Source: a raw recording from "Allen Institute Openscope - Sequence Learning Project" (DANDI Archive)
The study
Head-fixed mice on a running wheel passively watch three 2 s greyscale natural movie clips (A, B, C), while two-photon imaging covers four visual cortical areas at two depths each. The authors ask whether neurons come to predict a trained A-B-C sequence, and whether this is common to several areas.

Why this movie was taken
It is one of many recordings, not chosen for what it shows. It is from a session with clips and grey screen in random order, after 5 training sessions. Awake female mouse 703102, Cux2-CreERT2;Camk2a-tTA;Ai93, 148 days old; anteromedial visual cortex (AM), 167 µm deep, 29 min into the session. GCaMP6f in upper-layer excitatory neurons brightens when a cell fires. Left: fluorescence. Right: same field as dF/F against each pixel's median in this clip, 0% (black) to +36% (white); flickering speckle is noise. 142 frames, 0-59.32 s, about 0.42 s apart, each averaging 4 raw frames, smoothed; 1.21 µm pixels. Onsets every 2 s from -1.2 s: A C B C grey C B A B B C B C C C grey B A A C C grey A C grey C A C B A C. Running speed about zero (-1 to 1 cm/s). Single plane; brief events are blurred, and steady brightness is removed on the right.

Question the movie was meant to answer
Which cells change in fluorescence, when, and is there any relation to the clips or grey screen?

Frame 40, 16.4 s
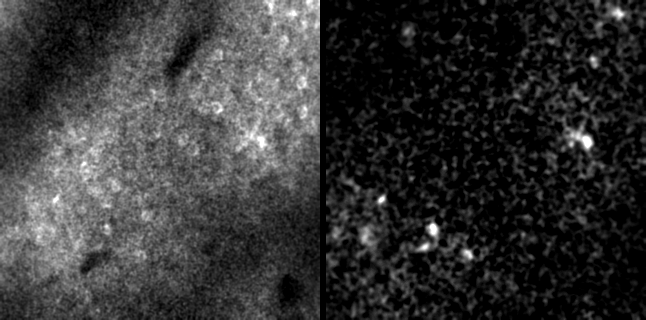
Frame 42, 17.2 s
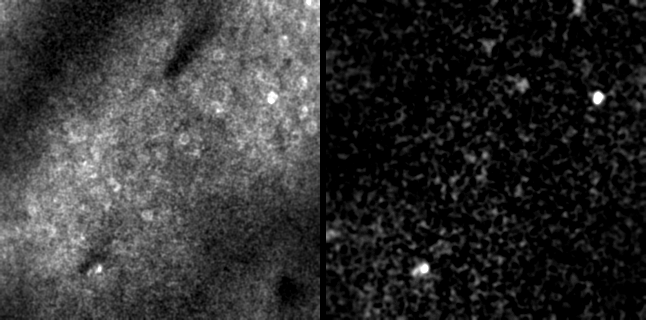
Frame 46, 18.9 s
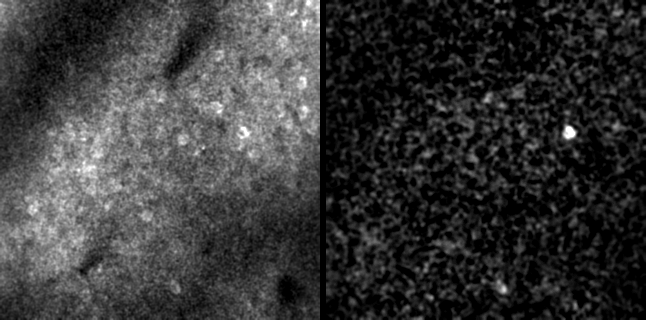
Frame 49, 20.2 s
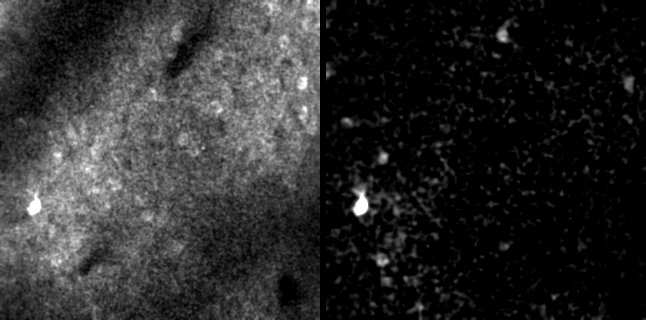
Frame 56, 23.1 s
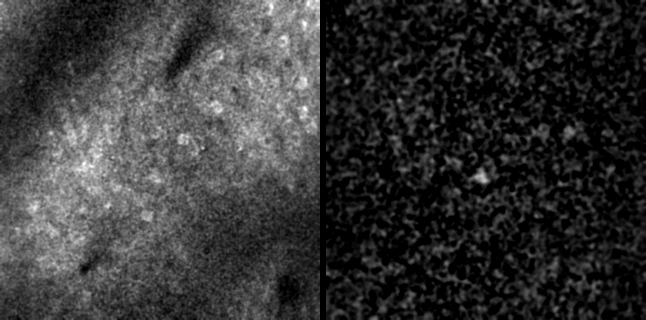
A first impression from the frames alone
Two neurons otherwise active late in C fire at the end of B, just before C starts. At 18.5 s (1.7 s into B) two of the four raised somata appear to sit where C-linked cells sit. One is the soma with the process that bursts at 10.1 and 20.2 s in C. The other is the late-C partner seen at 6.7, 26.5-26.9, 28.6 and 38.7 s. The notes counted both only as changing late-B companions. B to C is a trained step, so early recruitment of C cells is what learned expectation could look like. It could equally be loose tuning to late-clip images or spontaneous firing. It happens in one B only: at 4.6 and 22.7 s the late-B cell is almost alone although C follows. The match of positions comes from comparing contact-sheet frames; anticipation is inference.

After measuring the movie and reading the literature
Two clip-C neurons fire once during clip B
Two mouse visual neurons that usually fire late in movie clip C also fired together near the end of clip B, but in only one of seven B clips, so one minute of recording gives no support for learned expectation and does not reveal the cause.

Two things should come first. The tests that would decide between expectation and accident (every B in the session, the same cells before training, gaze) cannot be run on this 59 s excerpt. And one test of my own explanation came out against it (below).

In this AM field two neurons belong to clip C. A soma with a tapering process fires 1.3-1.5 s into C; a smaller cell fires 1.7-2.1 s into C. They pass threshold in 5 and 7 of 12 Cs. The first reader suspected that both also fired at 18.5 s, 1.7 s into a B. They did: centroids agree within about 2 px and footprints correlate 0.85 and 0.87 with their C events. The rises are z 5.5 and 8.1, and no cell dips below -3.7. The frame is not shifted, defocused or brightened. The rise is in the raw panel too. Averaging blurs its time to about 0.4 s, so it may touch the first tenth of a second of C.

This is seen in 1 of 7 Bs, and in 1 of 3 that C followed, whereas a late-B cell passes the same test in 7 of 7. Expectation is not supported: in random order every B should cue C; the cells mark the later part of C, not its start; and the partner was silent in the next C. In three other random movies, cells fired late in the trained predecessor clip in 0 of 138 cell-slots, against 4 of 116 for the other clip. One ordered movie leans the other way, 3 of 124 against 0 of 126, on three single events. The soma's next C response was also its largest.

I first tied the event to a busy spell with clustered off-preference firing. The field is busier around 15-21 s, but this B held only 8 events, and the clustering vanished once clip-edge events were classed properly (scan-corrected p 0.49). Cause is therefore untested. What remains is one unexplained co-firing of two variable cells, about 70%. Loose tuning to a feature common to late B and late C is next, about 19%.

This is the only B directly after a B, so C might have been due in that slot. It stands on 1 of 4 such slots and 2 of 6 late-C cells, so I give it 4%. Raised V1 activity when B is held in place of C is known, with no significant substitution effect (PMC10849505). Sparse, clip-timed, variable firing is known (PMC8397750). Only this single AM instance is new; no source paper was found.

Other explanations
1) Loose tuning to something shown late in both B and C: about 19%. For: both cells fire at a similar clip time, in the same frame. Against: 6 of 7 Bs empty in both cells (mean z over Bs, the event included, 0.7 and 1.6). Clip images were not available, so untested.
2) Learned anticipation of C: about 3%. Against: order is random, so every B should cue C, yet 1/7, and 1/3 of Bs that C follows; the cells fire 1.3-2.1 s into C, not at its start; the partner was silent in the C that followed (z -0.3); random sessions 0/138 v 4/116. For: the soma's next C response was its largest; ordered movie other4 3/124 v 0/126, three single events. The decisive tests, all Bs of this session and the same cells before training, cannot be run on this excerpt.
3) C-slot recall: the only B directly after a B here, so C was due, and the cells fired near their usual C time: about 4%. Against: 1 of 4 such B-then-not-C slots; the other three (A at 12.8, 32.8, 56.8 s) reach z 1.8 at most; 2 of 6 late-C cells took part.
4) Different overlapping cells, motion, bleed-through or noise: about 4%; checks speak against it.

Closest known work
Nearest, PMC8397750 (opened at keyword passages): V1 responses to a repeated natural movie are brief episodes precise in time, with variable gain and high trial-to-trial variability. Same: sparse clip-locked events, many missed trials. Differs: V1, no trained sequence.
PMC10849505 (opened at passages): L2/3 mouse V1, multi-day ABCD training; raised activity when B is held in place of C, no significant substitution effect, gray-period ramping present before training. Same: trained order, a B where C was due. Differs: V1, trial averages, not one event in AM.
PMC13496207 (opened at passages): passive mice, visual and parietal cortex; pre-stimulus ramping also in naive animals, against prediction. Differs: timing, not identity.
PMC10619982 (not opened; abstract): movie-fields, firing in particular movie segments.
Left as new: only the single instance in AM.

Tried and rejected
Different-cells test by centroid and footprint (could have refuted; confirmed identity). ROI and neuropil sweep. Registration, focus proxy, brightness, repeated frames. Detection in all six movies. WITHDRAWN: off-template clustering at 14.8-19.2 s (p 0.016), which counted early-B cell (272,97), and others at clip edges, as off-template; corrected scan p 0.49. The edge-tolerant rule in turn counts the partner's 18.5 s event as matched, so it is a conservative count. First category count of 3 late-B events in 70 late-C cell-slots included the same early-B cell; 2 remain. Ordered-session excess (4 v 1 pooled) rests on single events and is not claimed.
PROCESSING. Each frame averages 4 raw frames (0.42 s). Whether the stamp is start or middle is not stated; if start, frame 45 overlaps C by about 0.13 s, so 'before C' is good to about one frame. The rise at a stable position is also in the raw-intensity panel, so the dF/F median did not make it. The 59 s excerpt with 7 Bs does limit the count: an exact 95% interval for 1/7 is about 0.4-58%.

